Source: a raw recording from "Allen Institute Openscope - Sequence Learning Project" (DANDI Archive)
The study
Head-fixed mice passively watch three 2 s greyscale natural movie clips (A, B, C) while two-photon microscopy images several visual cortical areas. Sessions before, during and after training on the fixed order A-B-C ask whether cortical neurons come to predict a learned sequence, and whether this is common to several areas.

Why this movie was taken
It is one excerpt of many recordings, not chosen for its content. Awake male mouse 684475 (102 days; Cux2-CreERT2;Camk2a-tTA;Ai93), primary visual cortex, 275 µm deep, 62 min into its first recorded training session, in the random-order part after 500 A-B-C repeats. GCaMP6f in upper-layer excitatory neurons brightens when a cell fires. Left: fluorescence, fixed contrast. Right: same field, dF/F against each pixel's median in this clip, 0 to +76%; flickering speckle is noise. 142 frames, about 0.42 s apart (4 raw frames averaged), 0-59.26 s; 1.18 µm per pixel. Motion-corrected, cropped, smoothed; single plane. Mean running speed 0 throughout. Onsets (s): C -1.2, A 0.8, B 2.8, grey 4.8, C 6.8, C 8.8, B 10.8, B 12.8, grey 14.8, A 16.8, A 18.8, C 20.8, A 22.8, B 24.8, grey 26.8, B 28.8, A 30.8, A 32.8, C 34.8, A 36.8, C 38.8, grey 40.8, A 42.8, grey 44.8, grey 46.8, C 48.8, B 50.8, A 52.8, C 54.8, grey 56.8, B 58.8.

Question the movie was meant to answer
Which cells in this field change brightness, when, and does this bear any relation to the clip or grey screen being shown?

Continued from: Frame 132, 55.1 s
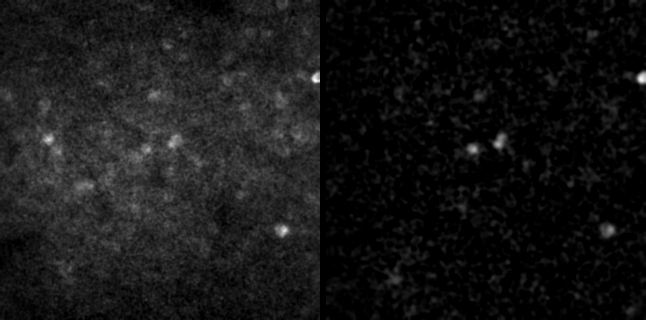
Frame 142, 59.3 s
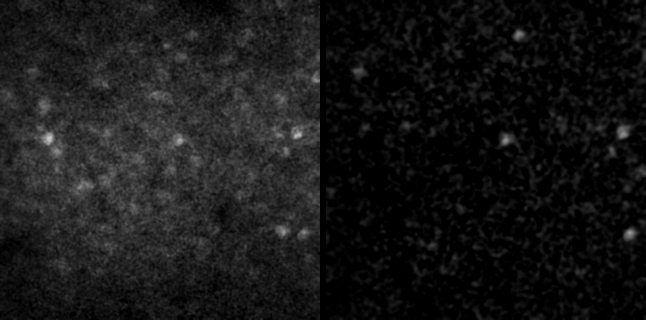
Single neurons keep bursting in turn through C and grey, so clips are not the only thing that sets when this network fires. The central pair that rose at C's onset is nearly gone by 56.3 s, leaving the central group silent 1.5 s into C, where it fired in early C clips. A neuron below and left of centre peaks by 55.9 s and has mostly cleared calcium 0.4 s later.

In grey, a cell just left of centre is at the display ceiling by 57.2 s. By 58.0 s two touching cells beside the persistently bright left neuron and the low-right cell's neighbour have joined. A neuron above and right of the centre rises at 58.4 s, before B, and remains active into it. By 59.3 s, right-edge and upper cells fire 0.5 s into B, but the excerpt ends before their response can be tested.

Overall, firing is sparse and variable yet linked to the clips. Across 94 cells, repeats of a clip recruit more similar patterns than different clips do, beyond every one of thousands of shuffles of the clip order, and average signal in grey is about half that in clips. Single cells respond on only some repeats, as in other mouse V1 recordings of natural movies, where responses are sparse episodes with variable gain (PMC8397750).

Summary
Excitatory neurons in upper-layer visual cortex receive visual, recurrent and feedback input, while inhibition generally keeps firing sparse. Spikes let calcium in, and GCaMP6f brightens and then dims over about a second. Here a small, changing set of neurons was active at any moment. One low-right neuron stayed raised from 0 to about 7 s, while most others fired briefly. Small groups returned at fixed moments of a clip: three central neurons late in two C clips (8.4, 10.5 s), two of them also, one weakly, at 0.4 s; a left-of-centre neuron at the end of the first four C clips; an upper-centre cell late in six of nine A clips. The persistently bright left neuron burst at 13.4, 25.6 and 29.4 s, each 0.6-0.8 s into B, and also late in A, with calcium spreading into its dendrites. The network was nearly silent during one grey (about 5.5 s) and during A (44.6 s), yet neurons fired in turn through grey at 45.0-48.8 s. Scattered cells joined a mid-B event at 51.7-52.1 s that collapsed by 52.5 s, and another group burst at 54.2 s.

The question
Mostly yes. The movie shows which cells brighten and when, and firing is related to the clip, though unreliably in any one cell. Across 94 cells, repeats of the same clip gave more similar patterns than different clips, beyond all of 3,000 shuffles of the clip order; clip orders from other recordings gave no such effect. Fourteen cells were clip-locked at p < 0.01, where about one was expected. Examples are the upper-centre cell (2.5, 18.5, 20.6, 32.8, 38.7, 54.6 s; 1.7-2.0 s into A), a lower-left cell early in A (1.3, 23.5, 31.5, 33.6 s), the upper-right pair in A (23.5-24.0, 33.6-34.0, 37.4 s) and a right-edge cell late in C (0.4, 8.4, 10.5, 22.3, 36.1 s). The central neuron fired late in both A and C. Each also failed on some repeats. Single spikes are mostly missed at this kind of resolution (PMC8060029), so a dark cell may still have fired. Mean signal in grey was about half that in clips, but grey did not silence the network. Prediction cannot be separated from visual drive in this excerpt.

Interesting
1. Scattered cells and the neuropil background rose together at 51.7-52.1 s, then fell. Shared input or an arousal shift could cause this, although the mouse was not running; a few weak cells had fired at this phase of B before. I am fairly sure it is neural, because neighbours were at different stages and the tissue did not shift in plane. Test with pupil and whisker video, simultaneous planes and a check of axial motion.

2. Several early clip-locked cells stopped responding in the last 15 s: the central group, the left-of-centre neuron, the left neuron in B and the upper-right pair. Adaptation, a change of brain state or chance could explain it; the excerpt is too short to choose. Test with the full session and pupil size.

3. Calcium filled the left neuron's dendrites at 25.6 and 29.8 s and had mostly left them within about half a second to a second, while the soma stayed at the ceiling. Back-propagating spikes are likely, local dendritic spikes possible. Test with faster dendritic imaging alongside somatic recording.

